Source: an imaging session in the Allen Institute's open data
# Strong gratings quiet most interneurons in upper visual cortex, and slow ones delay their recovery

Inhibitory neurons are usually expected to work hardest when the stimulus is strongest. In the upper layers of this mouse's primary visual cortex, most did the reverse. A high-contrast drifting grating suppressed 72% of 490 interneurons and excited only 20%. The majority were more active in front of a blank grey screen.

The speed of the grating changed the character of this suppression. Under a slow grating the excited minority rose at once, while the majority sank gradually and stayed low for about a second after the screen cleared. Under a fast grating the majority fell at once, ahead of most of the excited cells, and began to recover as soon as it ended. These differences in timing hint that the circuit has more than one way of turning its inhibition down.

## The cells and the experiment

Cortical interneurons fall into a few families. Parvalbumin (PV) cells inhibit the cell bodies of excitatory pyramidal neurons. Somatostatin (SST) cells inhibit pyramidal dendrites and most other interneurons. VIP cells mainly inhibit SST cells, and the Lamp5 and Sncg families add further kinds of inhibition near the surface. In this five-month-old female, all families could express the calcium indicator jGCaMP8s. The recording does not tell them apart, so any family name attached to a cell below is a guess. Pyramidal cells were not recorded.

A two-photon microscope followed eight planes, each 400 µm wide, from 38 to 322 µm deep, about 11 times a second for an hour. This spans layer 1 and layer 2/3, and may touch layer 4. The mouse had no task. It watched 1,091 gratings, each drifting in one of eight directions for two seconds, with one second of grey between them. In two 14-minute blocks, contrast varied from 5 to 80% at one cycle per second (1 Hz). In two others, speed varied from 1 to 15 Hz at 80% contrast. Another 29 trials were blank, and six minutes of grey divided the hour. The logged stimulus times ran 20 seconds early and were corrected against the cells' responses; the order of contrasts and speeds was also inferred from those responses.

The mouse never ran. It sat on its wheel and rocked it slightly about 39% of the time, which I call fidgeting. Many cells slowly brightened or dimmed over the hour, probably as the focus drifted. Responses are given as a percentage of each cell's average brightness, normally measured against the grey just before the grating.

## Seven in ten interneurons are suppressed

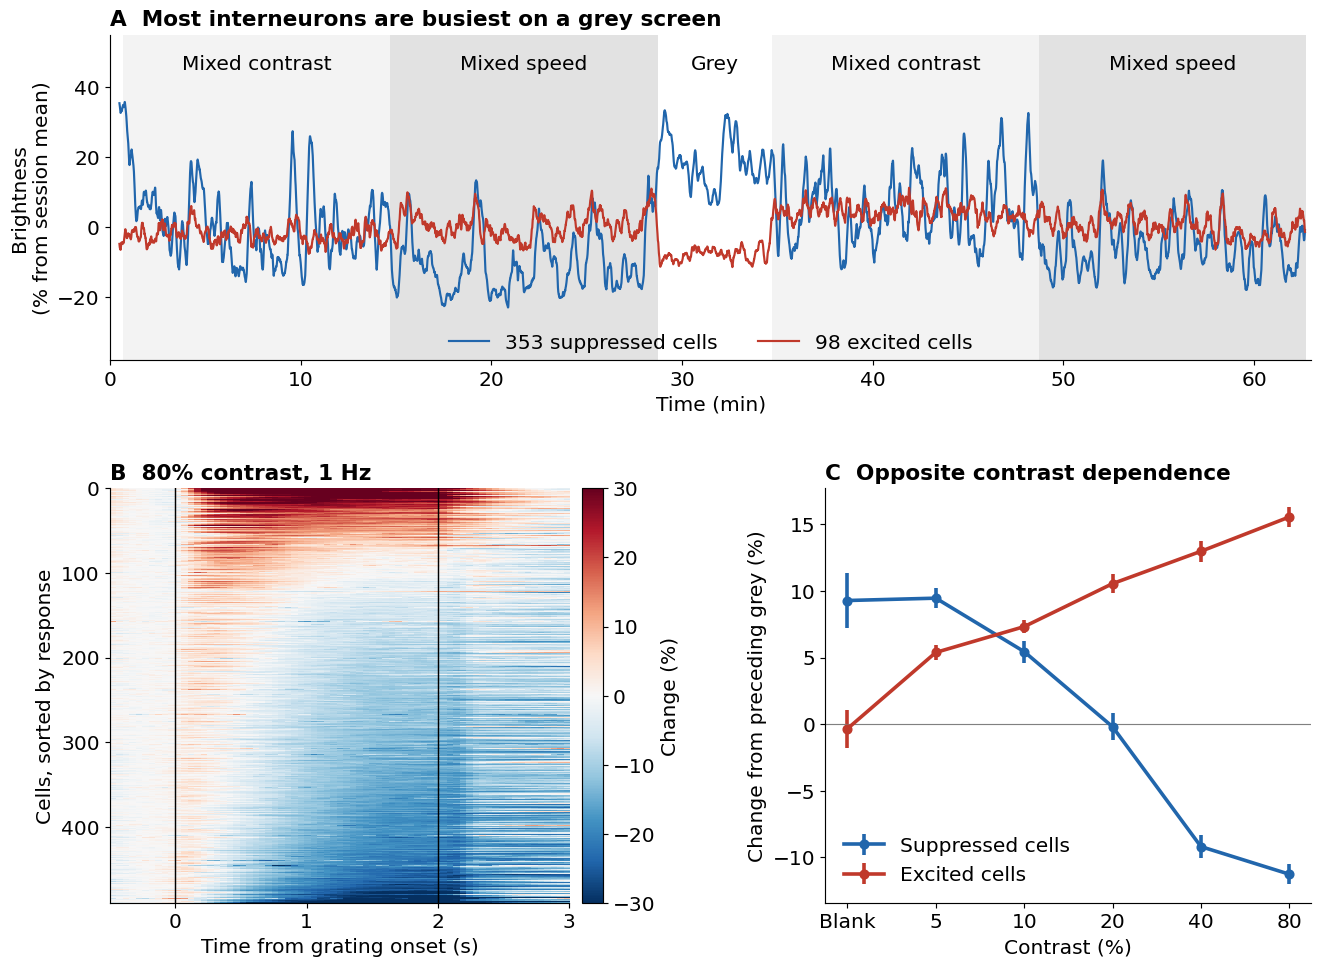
In the contrast blocks, an 80% grating at 1 Hz lowered activity in 353 cells, by a median of 10%, and raised it in 98, by a median of 14% (panel B). I call these the suppressed and the excited cells. Cells assigned to either group in the first contrast block kept their sign in the second 99% of the time. Suppressed cells were the majority at every depth, including 37 of 49 cells in the top plane, in layer 1. Excited cells were twice as common in the two deepest planes as above them, 32% against 16%.

The count depends on where the cells start. In the speed blocks they were already low, and only 44% of cells fell further under the same grating. Compared with blank trials, it suppressed nearly two-thirds in both kinds of block.

When strong gratings gave way to the long grey period, the suppressed cells became 28% brighter than in the preceding five minutes, and the excited cells 10% dimmer (panel A). The mouse fidgeted slightly less during the grey, so movement does not explain the rise.

The suppression is unlikely to be optical. Gratings can darken two-photon images through changes in blood vessels (Yogesh and colleagues, 2025), and that may contribute. But the suppressed cell bodies lost more of their light than the tissue around them, 12% against 7%, while other cells in the same planes brightened. The count stayed between 340 and 368 whether background fluorescence was fully subtracted or left in. It was 351 on trials when the mouse was still.

Other work has shown that strong gratings suppress VIP cells while exciting SST cells (Millman and colleagues, 2020). They also suppress Sncg cells, although one survey found the other families predominantly excited (Bugeon and colleagues, 2022). The surprise here is the proportion, even if imaging favours cells that are bright at rest. VIP and Sncg cells alone seem too few to make up 72%, so the suppression probably reaches PV and Lamp5 cells as well. The excited cells, deeper and growing with contrast, plausibly include many SST cells.

## Faint gratings carry information without lifting the majority

At first sight the suppressed cells seemed to like faint patterns, rising by 9.5% during a 5% grating. But they rose by 9.3% on blank trials (panel C). On average they were simply recovering from earlier gratings. Suppression overtook this recovery at about 20% contrast and was nearly complete at 40%. VIP cells are known to respond to faint gratings, but only weakly in stationary mice (Millman and colleagues, 2020), which may be why no net excitation appeared.

The circuit nevertheless registered the faint pattern. The excited cells rose by 5% at the lowest contrast and not at all on blanks. The pattern of activity across all cells identified which of four orientations had been shown on 88% of held-out trials at 5% contrast, and on 99% at 80%, where chance is 25%.

The excited cells were the more selective. At high contrast, 72% of them detectably distinguished among the eight directions, against 16% of the suppressed cells. The minority may inherit its preferences from particular sets of pyramidal cells. Yet the majority's weak preferences added up: the suppressed cells alone gave the orientation on about 85% of trials, at both 5% and 80% contrast.

## Faster gratings produce slower excitation

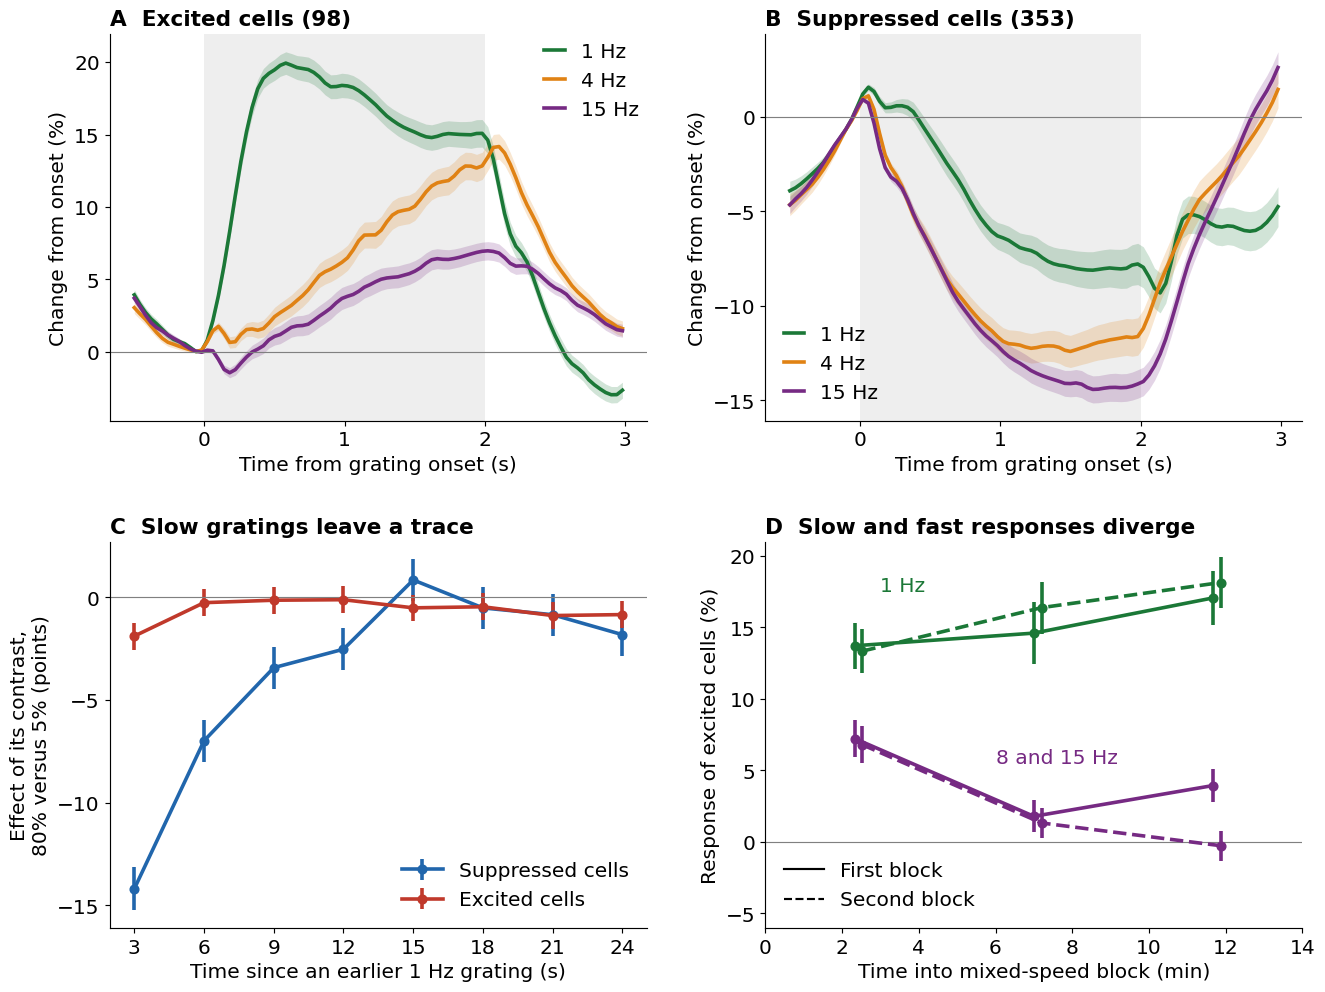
At 1 Hz the excited cells reached half their peak in 0.2 seconds, peaked at 0.6 seconds and then sagged. At 4 Hz and above they needed about a second to reach half their peak, and they went on climbing until the grating ended (panel A; shading and bars show standard errors).

This was not just a weak response looking slow. Forty-eight of these cells were also excited by fast gratings, and they reached almost the same peak at both extremes, 22% at 1 Hz and 21% at 15 Hz. Their half-rise time still lengthened from 0.2 to 0.8 seconds, and 46 of the 48 were individually slower. The ramp also appeared when the mouse was still.

SST cells have been divided into those that fade and those that build up during a sustained grating (Heintz and colleagues, 2022). Here, within two seconds, the same cells did either, depending on speed. Synapses from pyramidal cells onto SST cells strengthen with repeated use, so a weak but steady input could produce such a ramp. That explanation is a guess.

The suppressed cells changed in the opposite direction (panel B). Half a second into a 1 Hz grating they had fallen by only 1%, against 7% at 15 Hz. Even the slow grating acted promptly, though, halting a recovery that lifted them by 11% over the same time on blank trials. Half a second in, the excited cells had risen by 19% at 1 Hz and by 1% at 15 Hz. That 1% hides a split. The fastest grating suppressed 392 cells, 80% of the population, including 44 of those that slow gratings excited, while the cells that stayed excited had risen by 6%.

This is awkward for the simplest account, in which the excited minority inhibits everyone else. The timing fits at 1 Hz, but at 15 Hz the early suppression was stronger although its supposed source was much weaker. Nor did trials with unusually strong excitation bring deeper suppression. For repeats of the same stimulus the two groups rose and fell together, with correlations of 0.33 in the contrast blocks and 0.55 in the speed blocks after allowing for fidgeting.

Direct inhibition is not ruled out. Thirty-nine cells did rise early at 15 Hz, deeper cells went unseen, and shared arousal could mask an opposing influence. Another possibility is that fast gratings make interneurons lose excitation. Mouse visual cortex behaves as a network in which inhibition stabilises strong mutual excitation (Sanzeni and colleagues, 2020). In such a network, excitatory and inhibitory activity can fall together.

## Slow gratings delay recovery, and contrast leaves a ten-second trace

The suppressed cells also recovered differently. In the second of grey after a 15 Hz grating they regained 14 percentage points. After 4 Hz they regained 11, after 2 Hz five, and after 1 Hz only two (panel B). The difference between the extremes was significant in 275 of the 353 cells and reversed in 32.

Fast gratings did leave the cells lower, with more room to rebound, but an 11-point difference remained between trials that ended at the same level. The indicator cannot be the limit, since the same cells rebounded quickly after fast gratings. The stall was brief. On the nine occasions when a blank followed a strong slow grating, the cells regained 14 points between one and two seconds after it ended, about as much as after fast ones.

A fading effect carried across several trials in the contrast blocks, where every grating was slow (panel C). If the previous grating had been 80% rather than 5%, the suppressed cells sat 14 points lower during the current one. The effect was seven points for a grating six seconds back, 3.4 points at nine seconds and 2.5 at twelve, and it was gone by fifteen. For comparison, the current grating's own contrast was worth 24 points. The excited cells showed only a two-point effect of the previous grating and nothing earlier. Fast gratings left a trace too. In the speed blocks, the suppressed cells sat nine points lower during a grating that followed a fast one rather than a blank, and a slow predecessor added only two more.

The majority therefore held a running average of recent contrast, while the minority reported mostly the present. The excited cells fell below their starting level after a slow grating, so they could hold the others down only through inhibition that outlasts their firing. A shared excitatory input that tires and recovers slowly would also fit. In anaesthetised mice, visual cortical neurons prefer about 2 Hz on average, and 8 Hz gratings cause little consistent contrast adaptation (LeDue and colleagues, 2013). An afterimage left on the retina by a slow grating is another possibility.

## The preference for slow gratings grows over minutes, then resets

Within the mixed-speed blocks, the excited cells' response to 8 and 15 Hz gratings fell from 7.0% in the first third to 1.8% in the last. Over the same minutes their response to 1 Hz grew from 13.5% to 17.6% (panel D). The divergence was significant in each block after allowing for fidgeting, and it was stronger in the second. The one 20-minute break from fast gratings restored the starting values.

Fading dye or drifting focus would not move interleaved responses in opposite directions and then reset them. Fast gratings were new at the start of each block, so the inputs that carry them may adapt, or the arousal they cause may wane. Slow gratings showed no such fatigue. The response to strong ones held at 15 to 16% through the contrast blocks, where every grating was slow.

Across the whole hour the suppression did not wear off. It averaged 10.7% in the first contrast block and 10.8% in the second, and 93% of all cells responded with the same sign in both.

## Two groups alternate on grey and move together during gratings

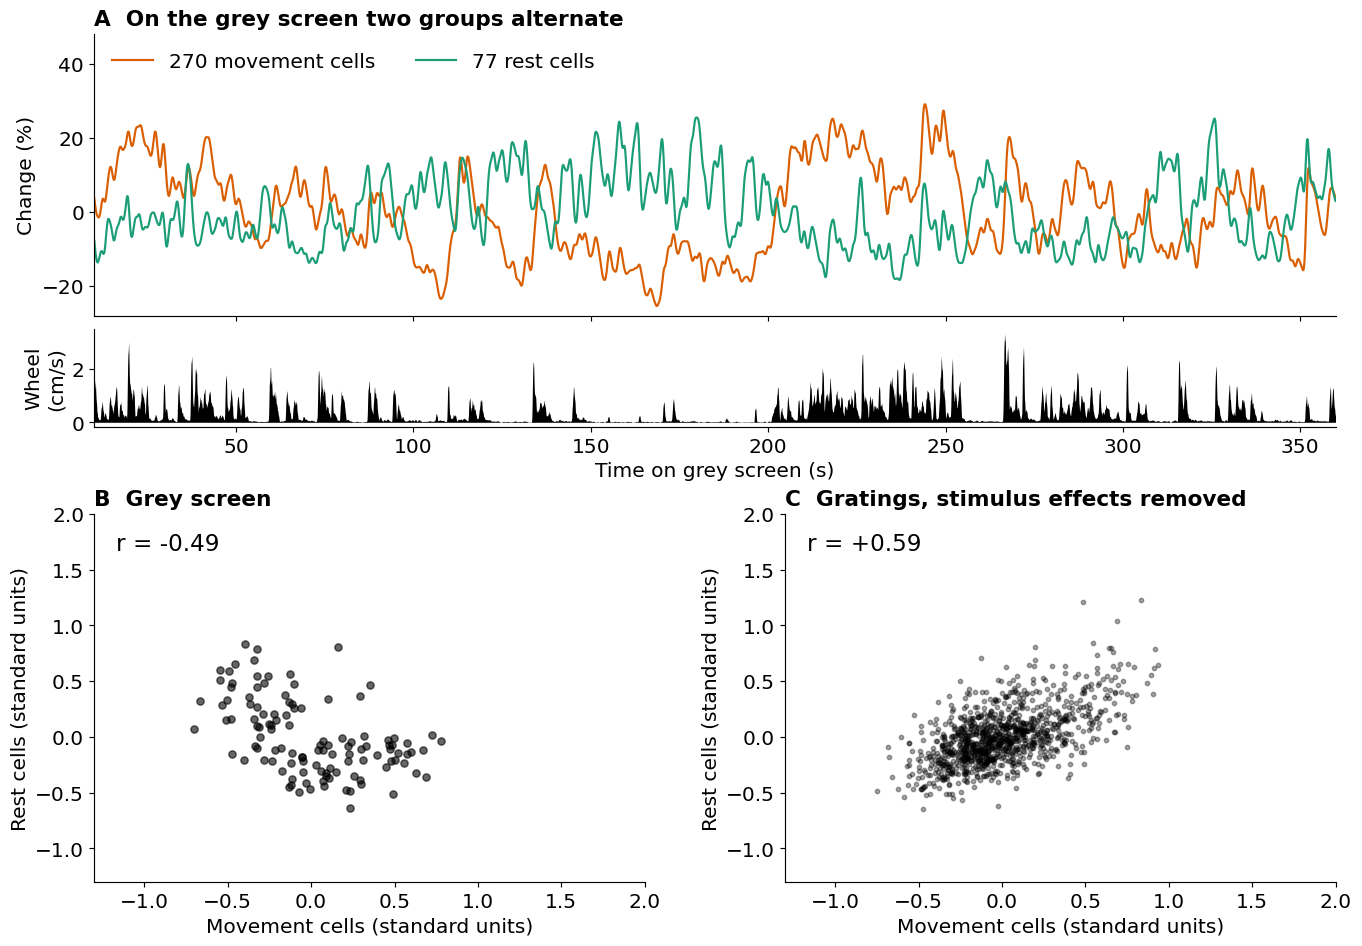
On the grey screen, small movements spread the population along a continuum. Some 270 "movement cells" rose with fidgeting and 77 "rest cells" fell, counting correlations beyond 0.2 in either direction (panel A). Each cell's allegiance was stable between the two halves of the grey period, with a correlation of 0.91 across cells. It was unrelated to whether the cell was drifting into or out of focus, which argues against a motion artefact.

Allegiance predicted the visual response. Strong slow gratings suppressed 85% of movement cells but only 44% of rest cells. The fastest gratings suppressed about 80% of each.

The two groups were opposed on grey, with a correlation of −0.49 (panel B). Sorting cells this way favours opposition, but groups chosen in one half of the grey period still gave −0.27 and −0.53 in the other. During gratings, once the effects of current and recent stimuli were removed, they fluctuated together, at +0.59 (panel C), and every six-minute stretch gave a positive value. The shift is firmer than the opposition itself: with background fluorescence left in, the correlation went from zero on grey to about +0.8 during gratings.

It was mainly the rest cells that changed. Their correlation with fidgeting went from −0.69 on grey to +0.03 in the contrast blocks and +0.28 in the speed blocks, while movement cells stayed above +0.6 throughout.

Shared fluctuation during gratings was large and widespread. One common pattern accounted for about a third of the trial-to-trial variance. Cells more than 300 µm apart were nearly as correlated as cells within 50 µm, 0.27 against 0.32.

Interneuron types are known to differ in their preferred brain state, with PV basket cells most active at rest and most VIP and Sncg cells most active during running (Bugeon and colleagues, 2022). The effect of running on interneurons also depends on whether there is anything to see (Pakan and colleagues, 2016). This session shows a similar dependence with mere fidgets. My guess is that rest cells follow local pyramidal activity, which arousal damps on a blank screen but amplifies during vision, while movement cells receive arousal signals more directly.

## A few cells respond best to speed and movement together

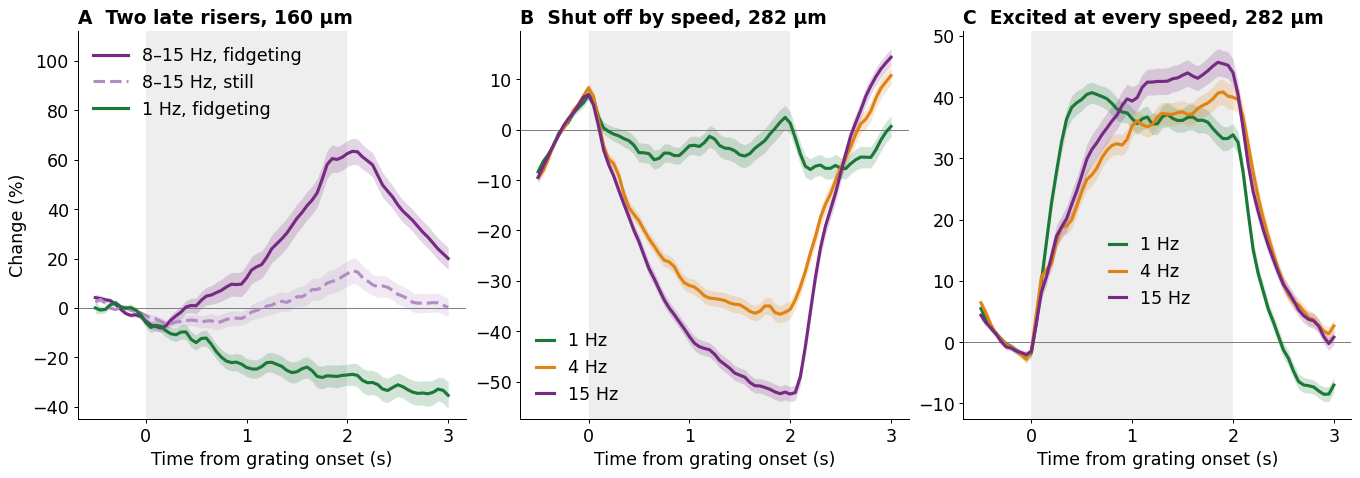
Fourteen cells broke the majority's rule. Slow gratings suppressed them, but fast gratings excited them, mostly in the final second. All lay 160 µm or deeper. Their late response averaged 19% when the mouse fidgeted and 4% when it was still.

The two strongest were in the same plane, 330 µm apart (panel A). With a fast grating and a fidgeting mouse they climbed by 55%. With the same gratings and a still mouse they rose by 10%. They fell during the interleaved slow gratings, but about as far on blank trials, so that fall was largely the fading of an earlier response. Their trial-to-trial fluctuations correlated at 0.86, against 0.27 for a typical pair, while the tissue around them dimmed slightly. They may share an input that signals fast visual motion during arousal, perhaps from a higher visual area or the thalamus.

Two cells at 282 µm show how different neighbours can be. One barely changed at 1 Hz but dropped on every one of the 113 trials at 15 Hz, by 43% on average (panel B). The other, about 150 µm away, rose by 35 to 40% at every speed and responded to fast gratings more promptly than most excited cells (panel C). If a handful of cells does impose the rapid suppression, it would be cells like this one. Both were rest cells on the grey screen, so a shared relation to behaviour did not fix what they did with a stimulus.

## What this session suggests

In this sitting mouse, strong visual input shifted activity from a large, weakly tuned population of interneurons that was busy on grey to a small, selective one. The large population carried the recent history of contrast and much of the influence of movement. Whether pyramidal cells received more or less inhibition overall is unknown, because calcium in a cell body does not measure the strength of its synapses.

These results come from one patch of cortex in one animal, without a pupil record, and a running mouse might show a different balance. The proposed mechanisms make a testable prediction. If fast gratings quiet interneurons by withdrawing excitation, nearby pyramidal cells should fall with them in the first half second, and silencing SST cells should leave much of that early fall intact.

